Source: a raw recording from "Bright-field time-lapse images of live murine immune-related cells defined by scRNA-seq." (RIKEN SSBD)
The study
Single live mouse cells were filmed in bright field (Nikon Ti2-E, 20x objective), isolated by an automated cell picker and profiled by single-cell RNA sequencing, which gave each cell its type. One set covers three cell lines; the other, which includes this file, covers primary peripheral blood mononuclear cells (CD4+ T, CD8+ T and B cells).

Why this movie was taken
It is one of many single-cell recordings in a collection pairing live images with sequencing-based identity, and was not chosen for a particular event. It shows one primary CD8+ T cell, unlabelled; brightness is optical contrast and depends on focus, not a reporter. There are 30 frames, 1 min apart (0 to 29 min), in one focal plane. The field is a 32 x 32 µm crop, enlarged 4x to 0.08 µm per pixel (original 0.32 µm), with fixed contrast and no frames dropped or averaged. The crop appears to be re-centred on the cell, so travel across the dish cannot be read. Any other cell in view is of unknown type. No treatment, stimulus or control is recorded; medium, temperature and substrate are unknown.

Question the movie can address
What do the shape, outline and internal texture of a live CD8+ T cell look like over 29 min, and do they change?

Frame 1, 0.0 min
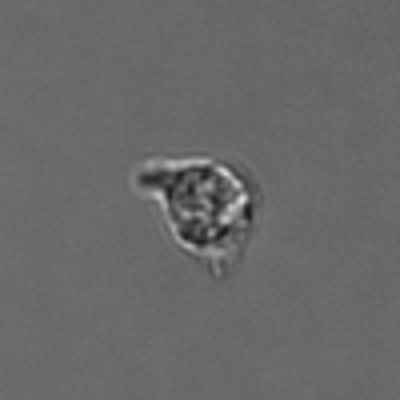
This CD8+ T cell appears polarised rather than at rest: its body is drawn out into a stubby knob on one side, while a faint, thin fringe of cytoplasm and a short spike extend from roughly the opposite side. CD8+ T cells patrol blood and lymphoid tissue, testing other cells for foreign peptide on MHC class I. In other work, circulating lymphocytes are nearly round, with a large nucleus inside a thin rim of cytoplasm. When they crawl, branched actin pushes a thin lamella forward, and myosin II squeezes the rear into a uropod, a thick stalk that collects organelles.

The body here is about 7 µm across, as expected for a small mouse lymphocyte, and its mottled interior is probably mostly nucleus, although chromatin and organelles cannot be separated without a label. The knob, about 2–3 µm long, is thick enough to refract strongly and fits a uropod; the fringe fits a lamella, and the spike a filopodium or retraction fibre. A bleb or early damage could also produce a knob, but the outline is sharp and continuous.

One frame cannot show which end leads. That will depend on whether the asymmetry persists, turns over or collapses, and on whether the cell travels, which re-centring leaves readable only as a shift of the faint background behind it.

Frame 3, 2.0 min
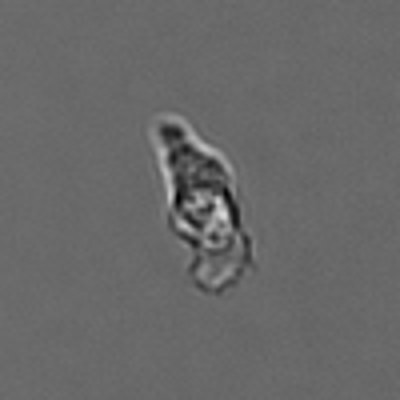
The T cell has elongated into the hand-mirror shape of a crawling lymphocyte and is travelling, so the asymmetry is active rather than a fixed deformity. It stretches from about 9–10 µm, knob included, to roughly 14 µm, while its body narrows to about 5 µm. In the first minute its two ends swing by some 60° in the same rotational sense, and the faint fringe gives way to a flat sheet some 4 µm across, spread to one side of the body; by 2 min a narrower lobe lies nearly in line with the long axis. Replacing a sheet within a minute fits fast Arp2/3-driven actin assembly and withdrawal, probably how the cell probes and steers.

The opposite end draws into a smooth cone, then shows a dense, bulbous tip again, which favours a contractile uropod over a bleb or damage. Its strong halo suggests it is thicker or raised off the substrate, while the flat lobe probably touches it. The nucleus has probably deformed to fit the narrowed body, but its border is unclear. Against the faint background the cell moves about 14 µm and then 10–11 µm, the second step straight toward the lobe. The lobe therefore leads and the dense end trails, although passive drift could add to the distance.

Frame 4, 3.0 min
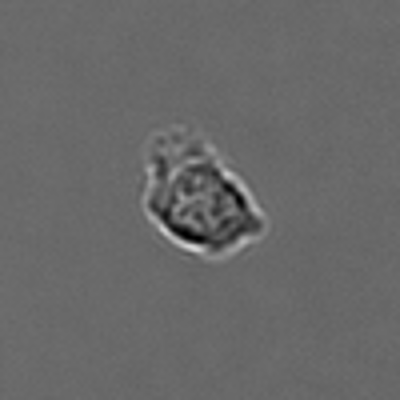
The T cell has pulled in its long shape and rearranged its polarity, and it nearly stops while doing so. It shortens from about 14 to 11 µm, while the body widens to 6–7 µm. The flat lobe is gone, and near its former side sits a short, dense nub. Where the bulbous tip stood, a faint, ragged fringe now reaches 2–3 µm beyond the body, so the tail-to-front axis has changed by about 150°. After moving 10–14 µm in each of the two previous minutes, the cell is now displaced by only about 1 µm.

The thin fringe probably marks new actin-driven protrusion and the nub a small contracted rear, which would make this a near reversal. That requires Rac/Arp2/3 activity and myosin contraction to swap ends within a minute; the stall fits an old front that has lost its push before a new one takes over. The cell could instead have detached, recoiled and turned; one-minute sampling cannot separate these.

A rounded inner border now lies beneath the fringe, probably the nucleus relaxing as the squeeze eases, though a focus shift could also sharpen it. The continuous outline argues against lysis.

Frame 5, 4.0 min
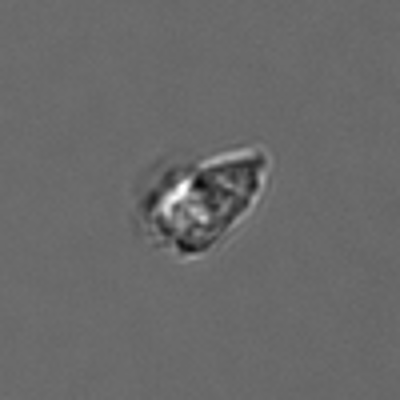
The T cell has set off roughly toward its ragged fringe, so the new thin end is its front. It moves about 14 µm in this minute after hardly moving in the last, on a course roughly 105° from its earlier one. Its polarity axis swings through about 70° while keeping a thin end opposite a dense, tapered one. The ragged fringe has shrunk to a rim about 1–2 µm deep along the blunt end, and the pointed end now lies on a different side. Both ends shifted in the same rotational sense, so the front probably steered and the rear realigned. The swap of ends at 3 min was therefore a real change of direction, whether by reversal or by a sharp turn missed between frames.

Length remains about 11 µm, but the short nub has become a broader wedge with nearly straight sides, as if tension in the actomyosin cortex were pulling it taut. The sharp bright band beneath the fringe probably marks a steep step or fold between thick body and thin rim; tilt or defocus could exaggerate it. The rounded inner border seen at 3 min is lost, so whether the nucleus deformed cannot be judged.

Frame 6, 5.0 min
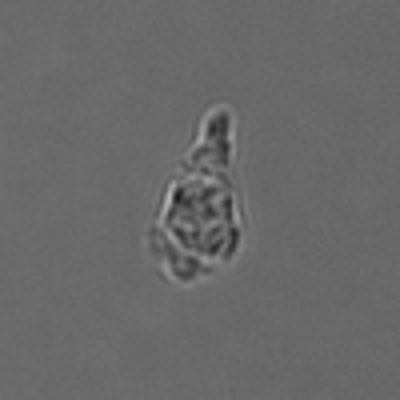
The T cell has stretched back into a hand-mirror shape while it keeps travelling, so the contraction at 3–4 min neither erased its polarity nor held it in place. Length rises from about 11 to 14 µm as the straight-sided wedge becomes a stalk roughly 5 µm long and 2–3 µm wide, while its axis swings another 40–50°. The thin end shifts in the same rotational sense, and the cell moves about 13 µm to within some 25° of its new axis, again fitting a coordinated, steered turn.

The stalk fits a uropod, probably drawn out as the body pulls forward against a lagging or adherent rear and shaped by myosin II. At the opposite end, rounded lobes about 2 µm deep replace the narrow rim; these could be small lamellae or blebs.

Between them, a rounded compartment about 5–6 µm across now has visible borders at both ends, probably the nucleus sitting ahead of an organelle-rich tail. The intense band at 4 min is gone, so tilt or defocus probably did exaggerate it.

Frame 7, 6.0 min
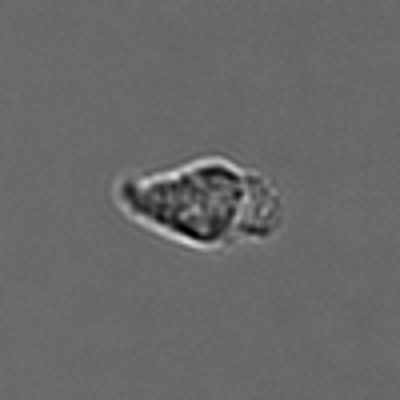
The T cell has turned again, by roughly 90°, while keeping its thin front and tapered rear on opposite sides, so its polarity outlasts any one direction. Both ends shift by a similar amount in the same rotational sense, and the path bends with them: the cell moves about 14 µm to within some 15° of its new axis. That fits a steered turn with the rear following better than a weakly attached cell pivoting in place, although one-minute sampling cannot exclude loss of one tail and regrowth of another.

The 5 µm stalk has been absorbed into a straight-sided cone with a small dense tip, probably as myosin II pulls in the uropod and tightens the cortex. Meanwhile the scattered front lobes give way to one faint lobe about 3 µm deep and 5 µm wide, which favours an actin-filled lamella over blebs. Its dense side margin may be a ruffle or fold.

Total length falls only from about 14 to 13 µm, so rear shortening is largely offset by frontal spreading. The rounded compartment has lost its rear border; the nucleus may be wedged into the cone, but stronger edge contrast from thickness or focus could hide it.

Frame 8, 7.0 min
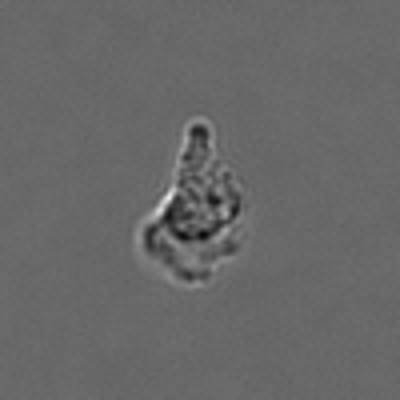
The T cell has turned back by some 80–90°, nearly restoring the direction it had at 5 min, and has spread its front. Both ends swing in the same rotational sense, opposite to the last turn, so the side excursion was brief. The cell covers about 20 µm on a course between its old and new axes, as a crawling cell curving round would. The lamella widens from about 5 to 8 µm while staying 3–4 µm deep. Its scalloped margin carries dense patches, probably ruffles or folds where actin-driven protrusion is uneven. A front this broad could let the cell steer by favouring one part of it, though that is a guess.

The cone has become a stalk about 4–5 µm long and 2 µm wide with a dense, rounded tip, repeating the cone-to-stalk change of 4–5 min. This suggests the uropod alternates between contraction and stretching rather than steadily retracting. Total length stays near 13–14 µm.

Ahead of the stalk, a rounded border fits a nucleus relaxing from the cone, with the lamella beyond it. The weaker edge halo fits a flatter, better-attached cell, but defocus would look similar. A small curved lobe on one flank could be a ruffle or bleb.

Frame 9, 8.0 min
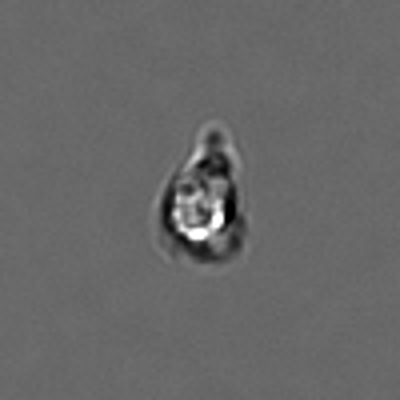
The T cell has pulled in both ends and contracted into a compact pear, but it has kept the same axis and keeps advancing, so shortening, turning and stopping need not go together. Length falls from about 13 to 11 µm, matching the contraction at 3–4 min, while the cell moves about 12 µm straight along its axis. The broad scalloped lamella has largely gone, leaving a shallow rim and a small lobe about 2 µm deep on one flank of the front. The stalk shrinks to a tip about 2 µm long on a broad cone.

Losing front and rear together suggests that myosin II contraction outpaced frontal actin assembly, probably returning cytoplasm to a thicker body. Continued advance makes a general loss of adhesion less likely, though drift could carry the cell. The side lobe may be a surviving part of the lamella or a new protrusion.

A rounded compartment about 4–5 µm across is now strongly outlined, probably the nucleus, and dense material behind it could be organelles packed at the uropod base. The softer outer edges suggest a focus change, which may exaggerate this contrast and hide thin lamella.

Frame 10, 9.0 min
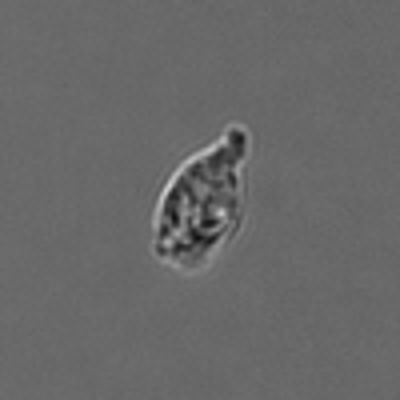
The T cell has kept its front and rear through the contraction and is only slightly re-extending, so shortening again changes its shape without erasing its polarity. Its length rises from about 11 to 12 µm and its axis turns just 20–25°, with both ends moving in the same rotational sense, a gentler correction than the earlier 90° turns. It moves about 10 µm, within some 15° of its new axis, so the course follows the front.

The flank lobe has largely gone, leaving a thin margin there, while a faint rim about 1–2 µm deep lies at the blunt front. This favours the lobe being a withdrawing remnant of the lamella, with actin assembly probably restarting beside it. The uropod persists as a dense knob about 2 µm long, and one flank forms a smooth arc into it, as a cortex under tension would.

The strongly outlined compartment has given way to even mottling. Its contrast at 8 min was therefore probably largely due to focus or cell height, and weakens my reading of it as a clear nuclear border.

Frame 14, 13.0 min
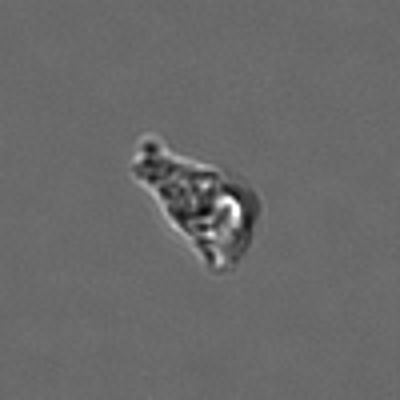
The T cell slowed and nearly rounded up, then rebuilt its front and tail, so polarity bends and partly resets rather than always turning as a unit. By 10 min the cell has moved only 6–7 µm and its uropod knob is absorbed into a rounded body about 7 µm across, probably through cortical myosin contraction, though tilt could hide a tail. A lobe 4 µm long remains on the former front side, where a faint, uneven fringe and a dense side lobe replace it by 11 min. Opposite them, the body has narrowed to a small, faint tip, so the tail is probably already re-forming.

By 12 min the cell is bent: a thick stub at the rear points almost across the body axis, opposite a thin lamella. Over the next minute the front shifts by roughly 90°, and the stub's direction now matches a knobbed stalk. This fits the rear beginning to reorient before the new front appears, though regrowth of both ends is possible. Meanwhile the cell speeds up to about 18 µm/min and its course varies by only about 30°, so the path bends less than the shape. The new front is a crescent about 7 µm wide, with a bright inner band that probably marks a ruffle or fold; focus may exaggerate it.

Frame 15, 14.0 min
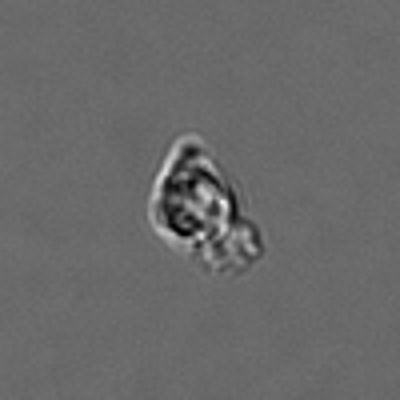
The T cell has pulled its stalk into a thicker body while shifting protrusion to one side of the front, so this turn looks more like steering than pivoting. Its axis swings about 35°, with both ends moving in the same rotational sense, and its length falls from about 12 to 11 µm. The 7 µm crescent has gone from one flank, leaving a lobed protrusion about 4–5 µm wide and 3 µm deep near its other end. Losing actin-driven protrusion on one flank while keeping it on the other would turn the cell, which supports the steering guess made at 7 min.

The knobbed stalk is now a cone with a small dense tip, probably drawn in by myosin II. The front's rounded lobes could be folded lamella or pressure-driven blebs as the cortex contracts; their uneven texture does not decide it. The bright inner band has weakened and broken up, as a transient ruffle would, though the stronger body halo suggests that cell height or focus also changed.

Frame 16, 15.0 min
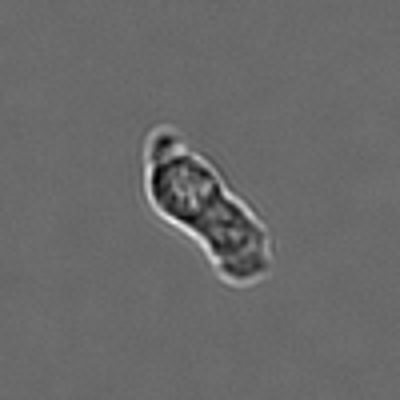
The T cell has pushed its body into the side that protruded at 14 min, supporting the steering guess: the front chose a direction and the bulk followed. The lobed protrusion stood off one corner of the pear-shaped body. Now the body lies in line with it, and the cell has stretched from about 11–12 to 14 µm.

The new front is about 4–5 µm wide, mottled and bounded like the body, so cytoplasm has probably flowed into it under myosin-generated pressure, with actin assembly also possible. No broad thin lamella is visible, although the lobe may simply have lifted or focus may hide a thin margin.

A shallow waist about 4 µm wide separates this front from a rounded compartment about 5 µm across. That compartment is probably the nucleus, which would put it nearer the rear than at 5 min; a bilobed nucleus spanning the waist is possible. The uropod persists as a dense knob about 2 µm long, bent off the new axis as if it has yet to realign.

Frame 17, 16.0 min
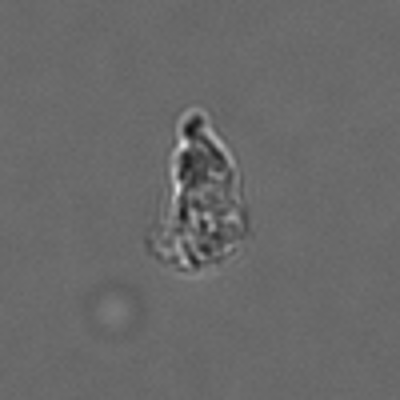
The T cell has turned its blunt front into a broad, flat one, so the push seen at 15 min became a spread rather than further elongation. The front widens from about 4–5 to 8 µm and its halo fades, as expected when a thick lobe flattens, probably through renewed Arp2/3-driven protrusion and contact with the substrate. Its scalloped margin and oblique ridges fit ruffles or folds, and a thin side lobe extends beyond one corner. The lobe may instead have been raised at 15 min and has now settled.

Length falls only from about 14 to 13 µm, the waist is gone, and the body tapers to a dense uropod knob still about 2 µm long. I suggested the knob had yet to realign, but it keeps nearly the same direction while the body and front swing about 35–40° into line with it.

The rounded compartment is no longer outlined. The nucleus may have deformed or moved forward as the waist opened, though flattening or focus could hide its border.

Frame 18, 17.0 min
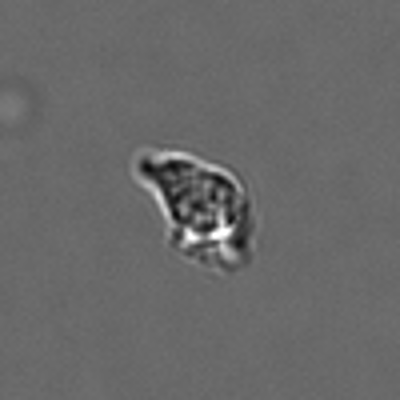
The T cell has contracted and swung its uropod into a new direction while keeping a thin front, so this turn lies mostly in the body and rear. Length falls from about 13 to 12 µm and the tail-to-front axis turns some 40°, but the front margin still faces roughly its former way. The scalloped sheet narrows from about 8 to 6 µm, leaving a rim 2–3 µm deep with a dense fold on one flank. The bright band at its base resembles those at 4 and 13 min and probably marks the step from thick body to thin lamella, although focus may exaggerate it.

Myosin II probably pulled cytoplasm back into the body, whose rounded front border may belong to the nucleus.

A defocused spot nearby shifts exactly with the faint background, so it is probably a fixed object that the cell has passed. Both show that the cell travelled about 18 µm toward its lamella, which supports the inferred front. That is fast for a T cell but close to the roughly 15 µm/min reported for activated human T cells on ICAM-1 and chemokine (PMC3153890); passive drift may contribute.

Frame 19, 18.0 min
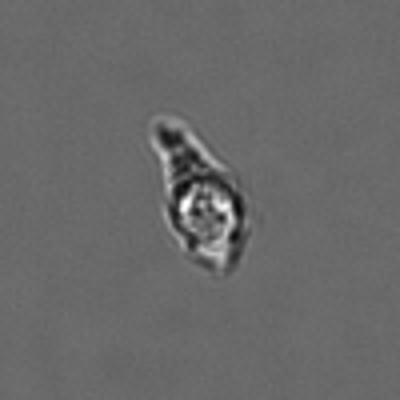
The T cell has stretched again and brought its rear more nearly into line with its front, partly undoing the bend seen at 17 min. Length rises from about 12 to 13 µm and the tail-to-front axis turns some 20–25°, mostly because the tail swings. The short uropod knob has become a mottled, tapering tail about 4–5 µm long with a dense tip, probably drawn out as the body pulls forward and shaped by myosin II.

The 6 µm sheet shrinks to a pointed rim 1–2 µm deep, so elongation here does not come from a spreading lamella. The dense flank fold persists as a thin margin, probably lamella folding or withdrawing along that side.

A rounded compartment about 5 µm across is again sharply set off from the tail, as at 5 min, supporting a nucleus ahead of an organelle-rich uropod. The weaker tail halo suggests that height or focus changed too, probably exaggerating this border.

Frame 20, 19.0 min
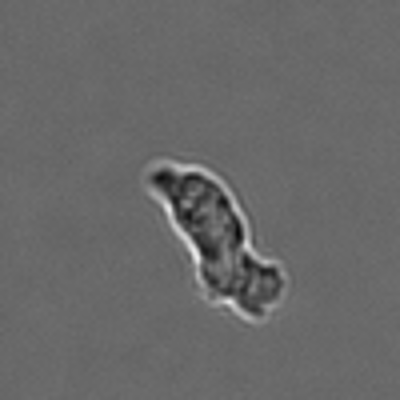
The T cell has pushed a thick, lobed front out to one side while drawing in its tail, so elongation now comes from the front rather than the stretched rear seen at 18 min. Length rises from about 13 to 14 µm, the body narrows from about 6 to 4.5–5 µm, and the axis turns some 20° toward the new lobe. That lobe, about 4–5 µm wide, emerges on the flank that carried the dense fold, so the fold may have been an early protrusion rather than withdrawing lamella, as I suggested.

The front is mottled and bounded like the body, as at 15 min, which fits cytoplasm pushed forward by myosin-generated pressure along with actin assembly. A smaller neighbouring lobe may be a competing protrusion.

The tail has shortened from 4–5 µm to a dense knob about 2 µm long, probably as myosin II pulled its contents into the body. The rounded compartment has lost its border; the nucleus may have elongated within the narrower body, but the stronger outer halo suggests that height or focus changed too.

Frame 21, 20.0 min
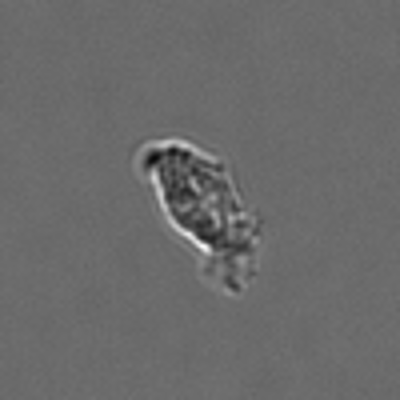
The T cell has flattened its thick front into a thin, ragged sheet while gathering its bulk into a wider body, repeating the thick-lobe-then-spread sequence of 15–16 min. The two lobes of 19 min are replaced by a faint front about 6 µm wide and 3–4 µm deep. The halo is lost there and along the adjoining flank but stays strong around the rear and other flank, which favours real local thinning over a whole-field focus change. This repeat suggests that pressure first pushes a lobe out, then Arp2/3-driven actin and substrate contact spread it, although the lobe may simply have settled from a raised position. Dense specks in the sheet are probably ruffles or folds.

Length falls from about 14 to 13 µm, the body widens to about 6 µm, and the axis turns only 10–15°, so polarity is kept. The uropod shortens to a dense nub about 1 µm long, probably pulled in by myosin II. The body's finer mottling does not reveal a nuclear border.

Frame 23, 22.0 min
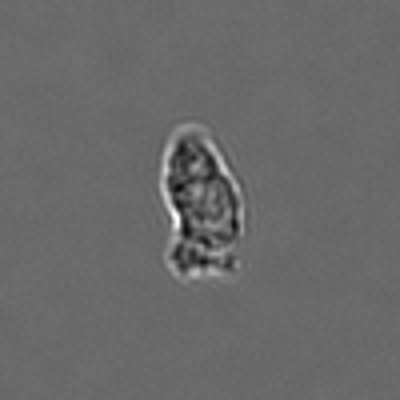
The T cell briefly split its front in two, then settled on one and turned toward it, the clearest sign yet that competing protrusions steer it. At 21 min the ragged sheet gives way to two lobes, each about 4 µm wide and roughly 75° apart, pulling the body into a triangle. By 22 min the outer side lobe has gone, and one front about 5 µm wide and 3 µm deep lies where the other stood. The axis has turned about 30° that way. The cell slows from about 19 to 11 µm/min as the split resolves, and its course bends toward the remaining lobe.

Rival Rac/Arp2/3 actin networks probably competed for membrane and cytoskeletal supply until one failed and contraction recovered its contents. The lobes could have merged between frames, but the course favours one winning over the other.

The rear tightens into a smooth, blunt cone without a distinct knob, probably through myosin II. A dense nub seen on one flank at 21 min is gone too; it could have been a bleb or a displaced uropod. A rounded compartment about 5 µm across again lies between front and rear, as at 5 and 18 min, supporting a nucleus ahead of organelle-rich cytoplasm, though focus affects its border.

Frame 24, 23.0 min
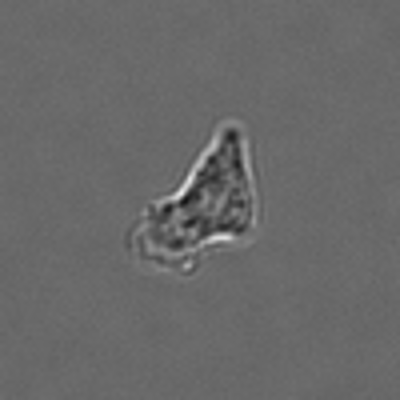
The T cell has shifted its front to one side and pulled its rear into a taut cone, another steered turn that keeps polarity intact. The tail-to-front axis swings some 35°, with both ends moving in the same rotational sense, and length rises from about 12 to 13–14 µm. The front at 22 min spanned the end of the body. Now one side carries a mottled lobe edged by a faint rim 1–2 µm deep, while the other is a blunt corner without an obvious sheet. This fits Rac/Arp2/3 activity persisting on one side and failing on the other, as I suggested at 14 min.

The blunt rear has narrowed to a dense tip, with nearly straight flanks and an inward-curving edge between corner and lobe. Myosin II tension between attached points could produce this shape, though adhesion is not visible. The small round bead on the front margin may be a bleb or folded membrane.

The rounded compartment is no longer outlined; its nucleus may have deformed within the triangular body, or focus may hide its border.

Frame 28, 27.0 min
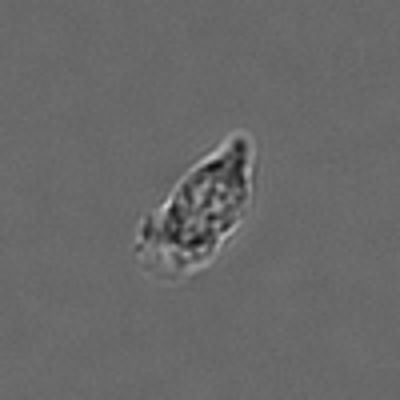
The T cell has swung its front back and forth and ended facing within about 5° of its 23 min direction, so here repeated steering produces little net turn. By 24 min the lobe I thought was winning becomes a lamella 3–4 µm deep, about 30° to one side, supporting that reading. The knobbed uropod is bent across the body and lags behind.

By 25 min the cell contracts to about 11 µm, with a folded front lobe replacing the sheet. At 26 min a new thin sheet emerges from the other side of the front, some 75–80° from the 24 min axis, and the tail has merged into a blunt rear. By 27 min the sheet lies back on the first side, about 6 µm wide, and the cell measures 13–14 µm.

Rac/Arp2/3-driven protrusion has probably failed and restarted at neighbouring sites while a broader front–rear polarity persisted. The dense tip returns at 27 min, so myosin II can probably absorb and rebuild the uropod without losing that polarity, though tilt might have hidden it.

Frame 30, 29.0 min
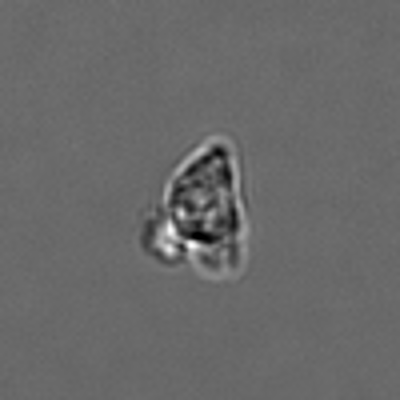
The T cell has split its front again, as at 21 min, and the recording ends before either protrusion wins. By 28 min it shortens from about 13 to 11 µm, its axis swings some 30–40°, and the single sheet becomes a ragged fringe about 8 µm wide, already parting into a denser side and a fainter one. By 29 min a clear notch divides this front into two lobes, each about 4 µm wide and roughly 60° apart, probably rival Rac/Arp2/3 networks. The lobes have opposite contrast, with a dark rim on one and a bright rim on the other, so one is probably lifted or folded out of focus.

The uropod knob has become a smooth cone with a dense tip, probably drawn in by myosin II. A rounded front border behind the notch probably belongs to the nucleus, though focus sharpens it.

Over 29 min the cell never settles into a lasting rest. Its front and tail are rebuilt repeatedly, its outline stays continuous, and length varies mostly between 11 and 14 µm. Against the faint background it averages about 15 µm/min, usually moving toward its thin front, and ends nearly 0.4 mm from where it began. This fits sustained migration, close to the roughly 15 µm/min of activated human T cells on ICAM-1 and chemokine (PMC3153890), although passive drift may add to it.

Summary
This CD8+ T cell crawls persistently while it keeps rebuilding its front and rear. Probably, Arp2/3-driven actin spreads a thin front while myosin II contracts the cortex and gathers a dense uropod; neither protein is labelled. A knob and faint fringe at 0 min become a hand-mirror shape by 2 min. The cell nearly stops from 2 to 3 min while its front and rear almost swap ends, then sets off roughly toward the new thin end. From 3 to 7 min its axis turns by roughly 50–95° per minute, and the 6–7 min turn undoes the one before. It contracts at 3–4, 8 and 25 min, usually without stopping. At 10 min it slows and nearly rounds up, regaining a small rear tip by 11 min and a knobbed tail in a new direction by 13 min. At 15–16 and 19–20 min a thick lobe gives way to a thin sheet. The front splits at 21 min, one lobe is lost by 22 min, and the front splits again at 28–29 min. Length varies mostly between 11 and 14 µm, and the outline stays continuous. Read against the faint background, it averages about 15 µm/min and ends nearly 0.4 mm away, usually moving toward its thin front.

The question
The movie answers this largely for one cell. Shape and outline change clearly: the cell is a knobbed, rounded body at 0 min, a cone with a faint lamella at 6 min, a pear with a side protrusion at 14 min, a narrow, lobed form at 19 min and a cone with a divided front at 29 min. The rear is usually smooth with a dense tip, whereas the front is lobed or ragged. Internal texture stays mottled, and its pattern changes, but focus and cell height alter it too. A probable nucleus is outlined only at times. One cell cannot define CD8+ T cells generally: another CD8+ T cell from the same plate stays nearly round. That round cell drifts at about 7 µm/min, so part of this cell's travel may be passive; its stall and sideways steps show that it is not simply carried along.

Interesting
1. The front divides at 21 and 28–29 min; by 22 min the cell slows, then heads toward the remaining lobe. Rival Rac/Arp2/3 networks may steer it. I am confident of the split and fairly confident of the change of course, less so of the cause; lobes could have merged. Image a Rac biosensor every few seconds, then activate Rac locally.

2. A thick lobe precedes a thin sheet at 15–16 and 19–20 min. Pressure may push out a lobe that actin and adhesion then flatten. My confidence is low to moderate, because a raised lobe could simply settle. Combine F-actin and membrane labels with 3D and contact imaging, and inhibit myosin II or Arp2/3 separately.

3. The uropod is absorbed at 10 and 26 min, yet a rear tip returns by 11 and 27 min, and the course changes little through either loss. Some polarity memory may outlast the visible tail. My confidence is moderate, since tilt could hide the tail and drift could steady the course. Track myosin II, ezrin and the centrosome in 3D, comparing controls with ROCK-inhibited cells.

